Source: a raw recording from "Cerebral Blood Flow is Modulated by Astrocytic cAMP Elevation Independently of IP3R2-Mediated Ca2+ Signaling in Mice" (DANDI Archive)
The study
Astrocytes wrap the brain's blood vessels. The authors ask whether raising astrocyte cAMP with bPAC, a blue-light-activated adenylyl cyclase, changes vessel diameter, and whether this needs calcium release through IP3R2.

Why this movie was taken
It belongs to the comparison group for the bPAC mice, one of several control recordings with different pulse lengths. The mouse is an 11-week male under ketamine-xylazine; the file's strain field names an Itpr2 line, but the caption calls it a control. Somatosensory cortex is viewed from above with a one-photon macroscope. Albumin-mScarlet labels plasma, so surface vessels are bright. Left: fluorescence. Right: smoothed change from the first 18 s, -5% (black) to +5% (white); bright lines on both walls mean widening, dark lines narrowing, one of each movement. Blue light is on from 18.9 to 19.9 s; its leak can dim all vessels then. The clip runs 0 to 119.2 s in 150 frames, about 0.8 s apart, each averaging four raw frames (an excerpt of 600 of 1600). Small sideways shifts were corrected and broad brightness changes divided out, so uniform changes are hidden. Scale unknown; orientation may be altered.

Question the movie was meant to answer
In a control mouse, does the diameter or brightness of surface vessels change around a 1 s blue-light pulse, and if so where and when?

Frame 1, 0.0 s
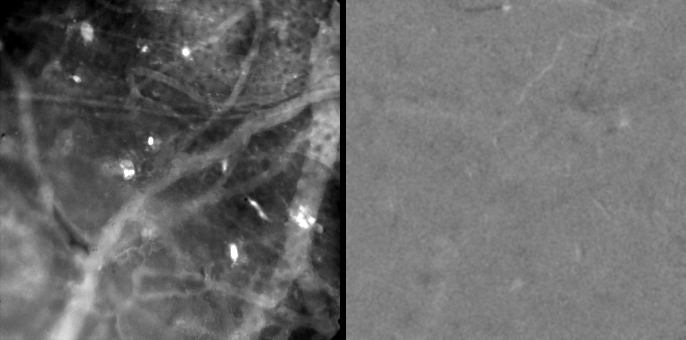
The surface vessels of the somatosensory cortex are near their resting state, about 19 s before the blue pulse. Albumin-mScarlet fills the plasma, so the frame shows a broad branching trunk and a wide vessel beside it, both probably veins, crossed by narrower vessels, some possibly pial arterioles. The compact bright spots are perhaps meningeal or perivascular macrophages that have taken up albumin.

Arteriolar smooth muscle sets diameter: calcium drives myosin contraction, while cAMP and cGMP relax it. Veins have little contractile muscle and change more passively. Astrocyte endfeet wrap vessels within the cortex and can release vasoactive signals. In bPAC mice, blue light would raise astrocyte cAMP; as a control, this animal should lack that step, although the Itpr2 strain entry leaves its genotype unclear. The pulse therefore tests what light alone does. In other work, blue light dilated arterioles, but not veins, in opsin-free mice under this same anaesthesia (PMC5290324), so a null result cannot be assumed.

The change map is almost flat, so diameters lie close to their 18 s average. A faint light line along a fine vessel and a dark patch where narrow vessels meet the trunk are probably small local differences in plasma content; no vessel shows matching changes on both walls.

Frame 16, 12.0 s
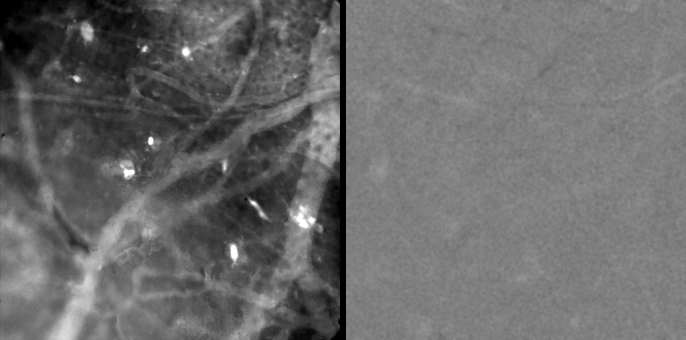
The cortical vessels stay at rest in calibre, but their plasma content already fluctuates. The narrow vessels meeting the trunk start about 0.6% below their average, jump to 0.6% above it at 5.6 s and settle by 9 s. A short stretch along the trunk's wall is brighter than average from about 1 to 8 s, then falls below it by 12 s. A narrow, looping vessel darkens, most at about 6 to 7 s, recovers by 8 to 9 s and is faintly lighter by 12 s. The fine vessel that was light at the start darkens, lightens again near 10 s and is dark now.

The junction swing takes about a second and involves no paired walls, so it is too quick for smooth muscle; a change in the mix of plasma and red cells is likelier. The looping vessel's slower reversal could also be that, or vasomotion, in which arteriolar tone oscillates at about 0.1 to 0.15 Hz in anaesthetised mice (PMC10942987). The large presumed veins show no consistent change. Since these swings already exceed 1%, a light response must be larger, last longer or be tied clearly to the pulse.

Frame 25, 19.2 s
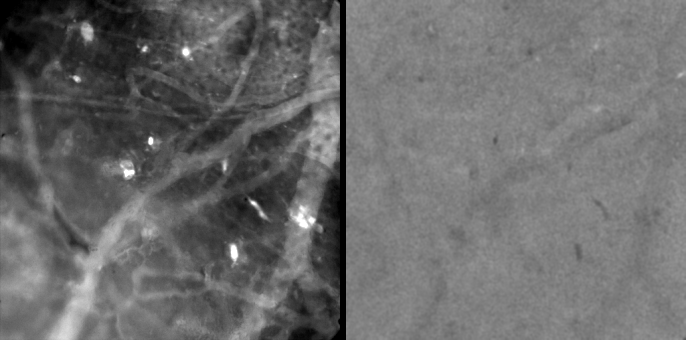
The vessels show no calibre change that can be credited to the light, which has been on for only about 0.3 s. The compact albumin-filled cells, the large trunk and the wide neighbouring vessel all darken slightly together. Cells and vessels have no shared reason to lose plasma label this fast, so leaked light, raising the background and then partly normalised out, is the likelier cause.

The clearest local change began before the pulse: a short stretch of the trunk's wall is dark from about 13 s and stays dark now. That same stretch was brighter than average in the first 8 s, so it has probably lost a transient excess of plasma label rather than moved or narrowed. The middle of the trunk also looks about 1% narrower from roughly 16 s, again before any light. The looping vessel lightened around 15 to 17 s, then faded, fitting weak spontaneous change.

In other work, arteriolar muscle takes around a second or more to relax visibly, so any response to light should be sought after the pulse.

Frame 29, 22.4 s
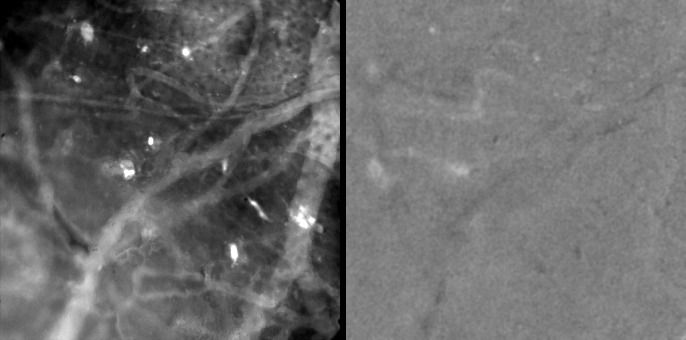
A local response may be starting in two places, but one of them was already changing. A diffuse patch beside a long side vessel jumps by about 0.7% between 20.0 and 21.6 s, roughly 1 to 2 s after light onset. A second patch, on a blurred vessel course beside an albumin-filled cell cluster, brightens from about 0.4% to 1.2% by 22.4 s. However, this course had begun creeping upward at about 14 to 17 s, before the light. More labelled plasma would fit early arteriolar relaxation, and the blur could mean vessels slightly below the surface, but that is a guess.

The timing of the first patch suits smooth muscle. Neither change exceeds the junction's swing before the pulse, though, and matched bright walls are missing. The looping vessel lightens last, as it also did before the pulse. Two parallel fine vessels change in opposite directions, one losing and one gaining plasma signal.

The trunk's dark stretch persists from before the pulse, with no widening. The dimming of the albumin-filled cells has largely faded after the light ended, supporting the leak explanation.

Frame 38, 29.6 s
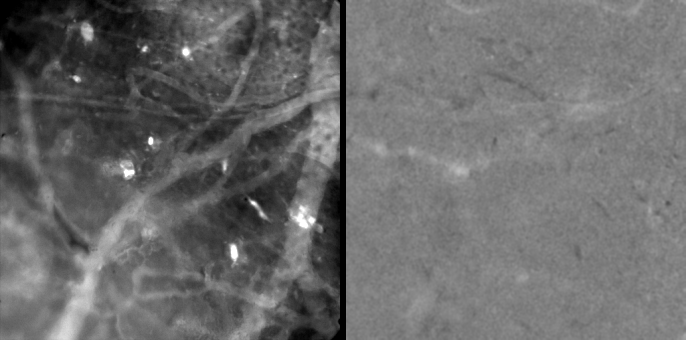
A light course of labelled plasma ending beside an albumin-filled cell cluster now gives the strongest candidate response. It becomes continuous and peaks at about 27 to 29 s, 8 to 10 s after light onset, with about 1.7% more signal next to the cluster and 1.2% upstream. A slightly deep arteriole relaxing and holding more plasma is plausible, though nothing here shows whether the vessel is an arteriole or a vein. No paired walls show, the rise began a few seconds before the light, and flow or plasma content could brighten it just as well.

The patch beside the long side vessel behaves differently: after its jump it decays smoothly and has almost gone by 29.6 s. The looping vessel's lightening is gone by 24 s and part of it is darker later.

Another diffuse light patch strengthens between 22.4 and 24 s where narrow vessels meet the trunk, and persists. One of the parallel fine vessels darkens abruptly at 25.6 to 28 s and recovers by 29 s across its whole width, fitting a passing red-cell-rich stretch. The trunk's short dark stretch stays, still without widening.

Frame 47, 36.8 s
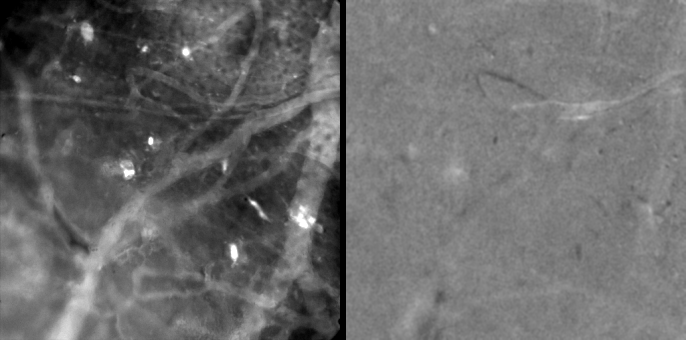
The presumed arteriole beside the albumin-filled cell cluster is only partway back to baseline. Its light course weakens and looks broken after about 30 s, and by 36.8 s the signal beside the cluster has fallen by roughly 40%, while the upstream patch keeps most of its gain. This rise and partial fall over roughly 15 s could be smooth muscle relaxing and regaining tone, but one incomplete cycle cannot separate a light response from slow spontaneous change.

The narrow vessels meeting the trunk now hold the clearest change. From 30.4 s a light line extends along them and beside the trunk, and it is clearest now, about 18 s after light onset. Two short parallel lines could be paired walls or neighbouring vessels. Extra plasma or dilation there is possible, though the late timing argues against a direct, immediate effect of the pulse.

The looping vessel darkens at 33.6 s, recovers at 34.4 s and darkens again now, too abruptly for muscle tone; shifting plasma and red-cell content is likelier. Two bright bodies lying on distant fine vessels brighten near 33 s while other albumin-filled cells stay steady, which also points to plasma in those vessels rather than tissue motion.

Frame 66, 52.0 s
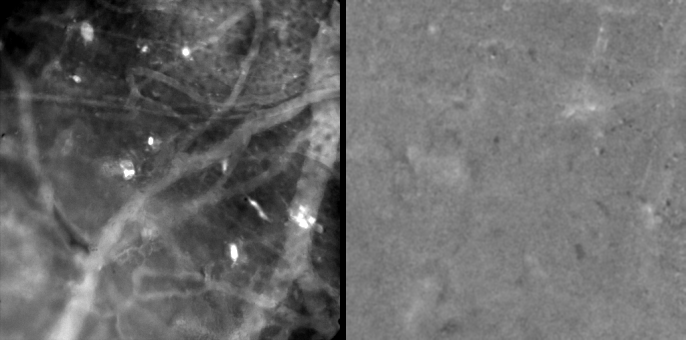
The presumed arteriole beside the albumin-filled cell cluster goes through a second, smaller rise without another pulse. It never returned to baseline; the cluster and upstream patches strengthen from about 41.6 s, peak with a faint bridge between them near 46 s, and are fading and diffuse by 52.0 s. The two peaks are about 18 s apart, slower than the roughly 0.15 Hz rhythm of cortical arterioles in anaesthetised mice (PMC10942987). Slow drift in tone or plasma content fits better than regular vasomotion. Recurrence without light weakens the case for a light-evoked relaxation.

The narrow vessels meeting the trunk are also changing: their light line shortens after 48 s to a compact patch, and the line beside the trunk fades. From 48 s the long side vessel entering this junction brightens across its width with two faint lines that may mark both walls, and its apparent width rises by about 4% near 50 s. That is the best case for brief widening here, but 28 s or more after the pulse, light is an unlikely direct cause, and extra plasma could mimic it.

The looping vessel's darkening vanishes at 39.2 s, returns by 41.6 s and is gone now, again too erratic for muscle tone.

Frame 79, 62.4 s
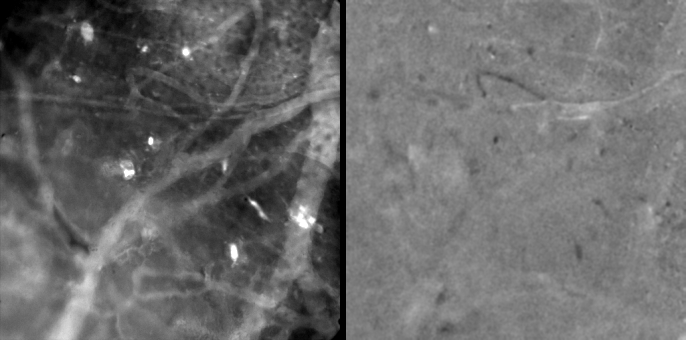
The narrow vessels meeting the trunk gain labelled plasma again, 36 s or more after the pulse, so the settling I described at 52.0 s was only a pause. By 55.2 s their compact patch has spread into a light line running on beside the trunk, and it persists to 62.4 s with short parallel lines at the junction. The trunk itself does not widen, so plasma-rich blood entering from the junction fits better than arteriolar relaxation.

The looping vessel lightens faintly at 53.6 s, darkens by 57.6 s, weakens, then darkens again now. It dims along its whole length and across its whole width, with no bright opposite wall, while its neighbour brightens. Red cells are therefore probably displacing plasma in the loop as plasma-rich blood fills the neighbour. Two bright bodies on distant fine vessels also brighten between 55.2 and 59.2 s and then recover. The vessels around them brighten too, while isolated albumin-filled cells stay steady, so these bodies probably sit on or in the flowing plasma.

The presumed arteriole beside the cell cluster stays faint and diffuse. Spontaneous fluctuation now matches or exceeds anything just after the light.

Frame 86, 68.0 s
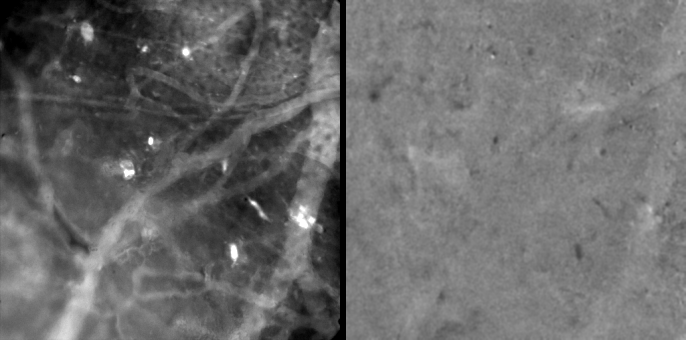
The most abrupt vessel signals clear about 48 s after the pulse, too quickly for a change in arteriolar tone. The looping vessel's darkening and the light lines at the narrow-vessel junction both peak at about 63.2 s, and both fade over the next 3 to 4 s. The loop is slightly lighter than baseline by 67.2 s.

Other fine vessels lighten at about 65.6 s as two bright bodies on this network brighten, and both have nearly recovered by 67.2 s. Isolated albumin-filled cells do not change, so a shift or refocusing of the whole tissue is unlikely; plasma-rich blood passing through connected fine vessels would light both together. The loop and junction reversing together also supports the plasma redistribution suggested at 62.4 s.

A blurred light patch persists at the junction, still about 1.5% above baseline, so slightly more plasma probably remains in vessels there. The presumed arteriole near the cell cluster stays faint and diffuse but above baseline, with no third clear cycle.

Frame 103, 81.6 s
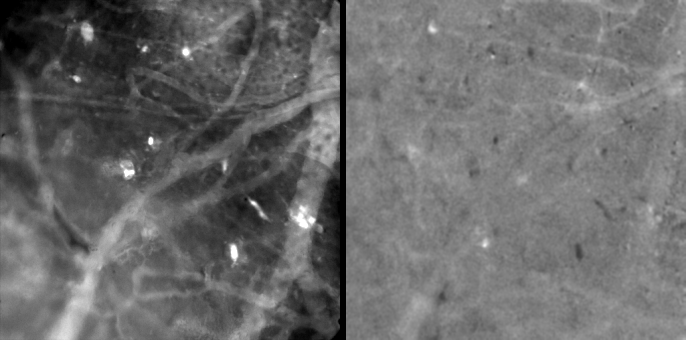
Several fine surface vessels and the bright bodies on them brighten together twice, 55 s or more after the pulse. At 75.2 s light lines run along the narrow vessels at the junction, several fine vessels and the trunk's edge, while the bodies flash brighter. All weaken by 79.2 s and return more faintly at about 81 s. Isolated albumin-filled cells stay steady, so a shared pulse of plasma-rich blood fits better than tissue movement. The dark line beside the trunk's light one could then be a red-cell-rich stream alongside it.

The presumed arteriole by the cell cluster lightens again at about 70 to 75 s, then fades near the cluster, while its upstream patch keeps climbing. Peaks 18 and then about 27 s apart are too irregular for a clear vasomotion rhythm, and do not look like one response to light.

Two bright spots also appear where no resident cell was obvious. One forms abruptly beside the trunk at 68.8 s, in the stretch that was also bright at the start, and decays over about 15 s, as a passing or briefly stuck plasma-rich pocket might. Another begins near the tortuous vessels at about 73.6 s and strengthens steadily. It lies in a dark gap between those vessels, so leaking albumin is possible.

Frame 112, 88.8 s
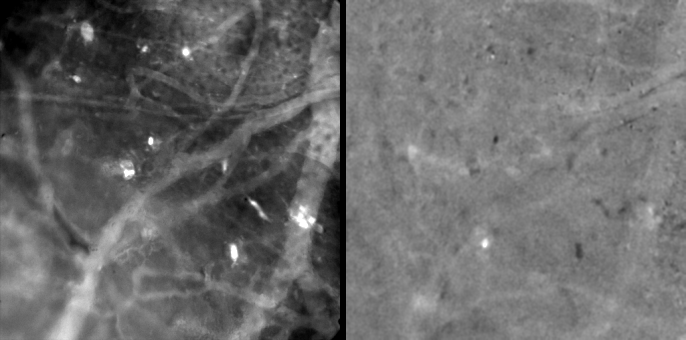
The presumed arteriole beside the albumin-filled cell cluster brightens for a fourth time, about 70 s after the pulse. Its upstream patch strengthens from 84 s, and by 86 to 88.8 s a light course reaches the cluster again. Slow recurrence with no new light shows that this vessel changes spontaneously, by tone or plasma content. Intervals of roughly 15 to 27 s are irregular, and the upstream patch now exceeds its level just after the pulse, so a slow upward drift lies under the cycles.

The other vessels change too abruptly for muscle tone. The distant bright body's flash is gone by 83.2 s, the long side vessel shows adjacent light and dark lines at 84.8 s, and the junction and trunk's edge brighten at 88.0 s with a dark line running alongside. The paired lines in the side vessel could be a very small local shift, but parallel plasma-rich and red-cell-rich streams would look the same, and the surrounding tissue is still.

The bright spot near the tortuous vessels stays put and keeps growing brighter, which argues against a mobile cell. Albumin leaking into the space between the vessels, or uptake by a cell there, fits better.

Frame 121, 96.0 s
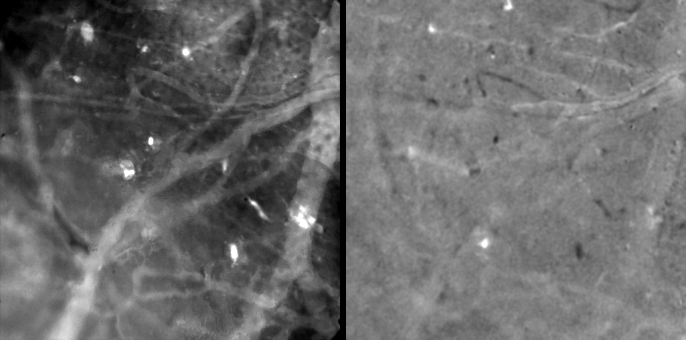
The presumed arteriole beside the albumin-filled cell cluster keeps its extra plasma signal. It weakens slightly around 89.6 to 91.2 s, then forms a continuous light course to the cluster from 92.8 s that is still present now. This fourth episode has lasted roughly 10 s, so it fits slow change in tone or plasma filling better than the rapid events elsewhere.

A short light course runs into the junction from 92.8 to 94.4 s, a possible local plasma gain, but it is no longer distinct by 96.0 s.

Between 94.4 and 96.0 s, the looping vessel switches from faintly light to dark while the junction vessels and several fine vessels brighten. Two bright bodies on those fine vessels brighten with them, one having started faintly by 93.6 s. The loop and junction changed in the same opposite way near 63 s. Muscle tone would not act this fast, and isolated cells and the tissue around them do not move. A repeated switch in how red cells and plasma divide among connected vessels is the likelier cause, about 76 s after the pulse. Light and dark lines run side by side from the junction along the trunk, as unmixed streams from different feeders would.

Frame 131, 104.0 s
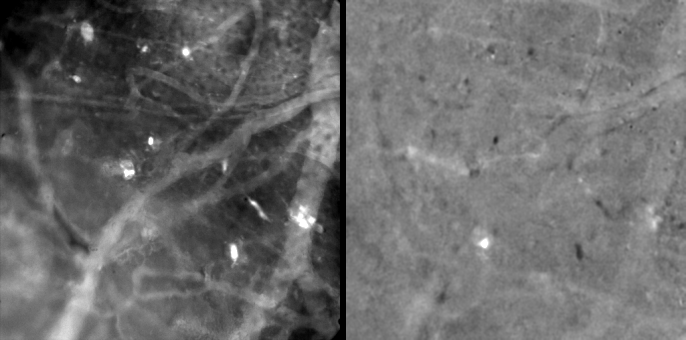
The presumed arteriole beside the albumin-filled cell cluster holds its extra plasma signal and now seems to extend past the cluster. A new light patch appears near the trunk by 101.6 s, and by 104.0 s a thin light line joins it to the cluster. If both belong to one slightly deep vessel, relaxation or plasma filling may be spreading along it, but the pulse ended 84 s ago.

One of the parallel fine vessels shows the reverse: a stretch darkens from about 97 s and largely recovers by 104.0 s. It dims evenly across its width, so passing red cells displacing plasma explain it better than movement.

The loop and junction vessels again change in opposite directions together, clearing by 98.4 s, returning at 99.2 to 101.6 s and fading by 104.0 s. One bright body on the fine vessels stays bright through most of this, so it does not follow the loop exactly; each vessel seems to receive its own share of plasma and red cells.

Elsewhere, labelled albumin is building up slowly. The spot by the tortuous vessels keeps brightening, a cluster on the wide vessel gains signal faster from about 97 s, and a beaded line lights up at one end of an elongated albumin-filled cell.

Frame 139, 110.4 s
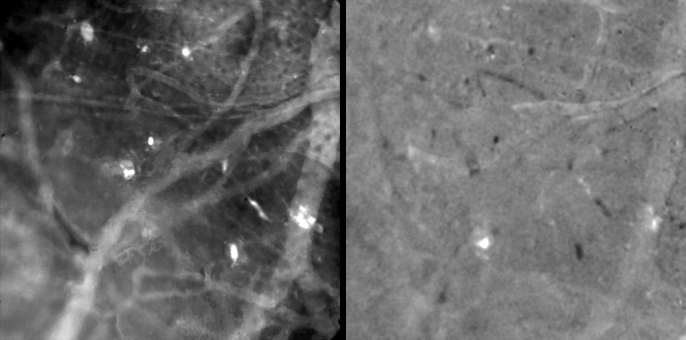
The presumed arteriole beside the albumin-filled cell cluster changes only slightly. Its upstream patch slips from its highest level, about 2.6%, to about 2.1% by 110.4 s, and the course looks thinner near the cluster, but roughly 1% extra signal remains there. This would fit a small fall in plasma content or a little regained tone, about 90 s after the pulse. The stretch beyond the cluster fades markedly between 104.8 and 106.4 s and is lost by 108.0 s, which weakens the spreading relaxation I proposed at 104.0 s; a brief plasma-rich passage fits better.

The junction vessels brighten at 106.4 s, weaken and brighten again from 109.6 s, as the looping vessel darkens strongly. A bright body on a distant fine vessel flashes at 106.4 and 109.6 s. By 110.4 s the body is dimming while the loop is still dark, so the two are not locked together, as expected if separate feeders carry varying shares of plasma and red cells. Isolated albumin-filled cells show no such flashes, so tissue movement is unlikely.

The bright spot near the tortuous vessels and the cluster on the wide vessel continue to gain signal.

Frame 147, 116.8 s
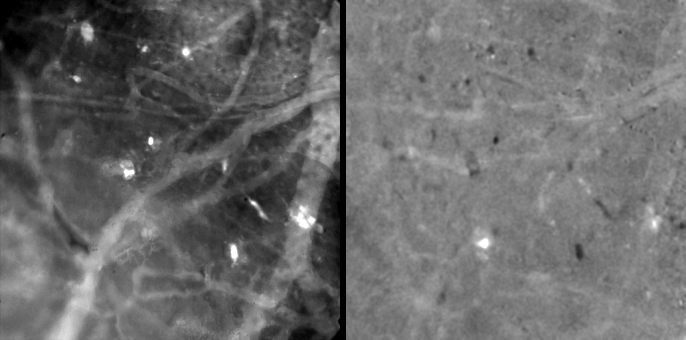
The presumed arteriole beside the albumin-filled cell cluster holds its extra plasma signal with little change. Its light course is easily seen from 111.2 s, at about 1% beside the cluster, while the upstream patch continues a slow decline. Some part of this vessel has stayed above baseline since about 20 s, so a slow drift with smaller waves describes it better than a vasomotion rhythm. Sustained relaxation or more plasma are both possible, and paired walls are still missing.

The looping vessel darkens most at 112.0 to 112.8 s, by about 1.7%, as the junction vessels brighten, and both fade by 114.4 s. A bright body on a distant fine vessel flares at 112.8 s but stays bright to about 115 s. Unequal timing in connected vessels favours shifting plasma and red cells over a single tissue shift.

The long parallel fine vessels lighten from 116.0 s, clearly by 116.8 s. Extra plasma is likely, but such a rapid onset 97 s after the pulse points to flow rather than a light response.

The bright spot near the tortuous vessels is still spreading outward from a fixed centre, as leaking albumin would.

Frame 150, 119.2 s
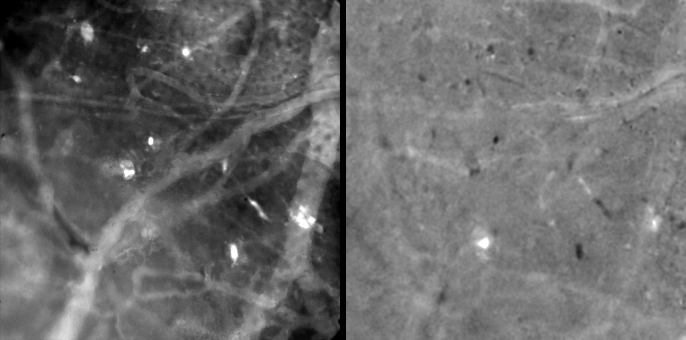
The surface vessels end the clip still fluctuating, with no change in calibre that can be tied to the pulse 99 s earlier. The long parallel fine vessels keep most of their extra plasma signal to 119.2 s, though it flickers from frame to frame. The junction vessels weaken at 117.6 s, then brighten by 119.2 s with a line beside the trunk, while a stretch of the looping vessel fades and darkens again. This opposite pairing, with light and dark lines side by side along the trunk, again favours plasma and red cells dividing unevenly among connected vessels.

The presumed arteriole beside the albumin-filled cell cluster keeps its light course to the end, a little patchier at 119.2 s. Sustained relaxation or slow change in plasma content remains possible.

Overall, the course's brightening began slightly before the light, and similar or stronger changes followed without further light, so this recording offers no convincing light-evoked dilation. In other work, suprathreshold blue light widened arterioles by about 24% under this anaesthesia (PMC5290324); no measurable vessel here widens by more than about 1% in the 12 s after the pulse. Smaller changes, or changes in vessels too blurred to measure, could be missed.

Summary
Plasma carries albumin-mScarlet through the surface vessels of the cortex. Arteriolar smooth muscle sets their calibre, whereas veins have little contractile muscle. As a control, this mouse should lack light-driven astrocyte cAMP, so the pulse tests light alone.

Plasma content fluctuated by about 1% before the pulse, most at a junction of narrow vessels with the trunk. During the pulse, cells and vessels dimmed together, probably through light leak (19.2 s). A presumed arteriole beside an albumin-filled cell cluster began brightening at about 14 to 17 s, before the light, and peaked at 27 to 29 s. It fell by less than half, rose again near 46 s, 73 s and from 84 s, and never returned to baseline.

Junction vessels brightened from about 23 s and fluctuated to the end. Their abrupt changes came with opposite changes in a looping vessel and with flashes in bright bodies on fine vessels. Isolated cells stayed steady and the tissue stayed still and in focus, so shifting plasma and red-cell content is likelier than movement.

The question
The movie answers partly. No measurable vessel widened by more than about 1% in the 12 s after the pulse; the clearest later widening, about 4% in a side vessel near 50 s, was too late to be a direct effect. Local brightness did change. The presumed arteriole was strongest 8 to 10 s after light onset (29.6 s), but its rise began before the light, later excursions needed none, and in a recording of the same field with a 200 ms pulse it dimmed instead. One diffuse patch beside a long side vessel followed the light more closely: it jumped by about 0.7% within 1 to 2 s of light onset and faded over 10 s (22.4 and 29.6 s). It did much the same in the 200 ms recording. It also rose later without light, so this is a lead to test, not a shown response. I see no convincing light-evoked dilation. Opsin-free arterioles can dilate to blue light under ketamine-xylazine (PMC5290324), but the light dose here is unknown, uniform changes are hidden, and this is one pulse in one animal.

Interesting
1. The looping and junction vessels repeatedly change in opposite directions (63, 96, 110 and 112 s), and light and dark lines then run side by side along the trunk. The loop dims across its whole width, as when red cells displace plasma, and the lines look like unmixed streams from different feeders. Confidence in redistribution is moderate; flow direction is not shown. Two-photon line scans of red-cell flow and diameter would test it.

2. A stationary spot of albumin appears near the tortuous vessels at about 73.6 s, gains about 7% by 119.2 s and spreads from a fixed centre in a dark gap between vessels. Local leakage is the likeliest cause; uptake by a resident cell remains possible. Depth stacks over time, with a second plasma tracer and a macrophage marker, would test this.

3. Several albumin-filled cells dim steadily from the first frames, by about 2.5% at the end, while a cluster on the wide vessel brightens by about 3%, faster after 97 s. Tracer held inside cells may bleach while flowing plasma is renewed; the cluster may still be collecting albumin. Confidence is moderate for bleaching and low for collection. Varying excitation exposure and allowing dark recovery, with macrophages labelled, would test it.

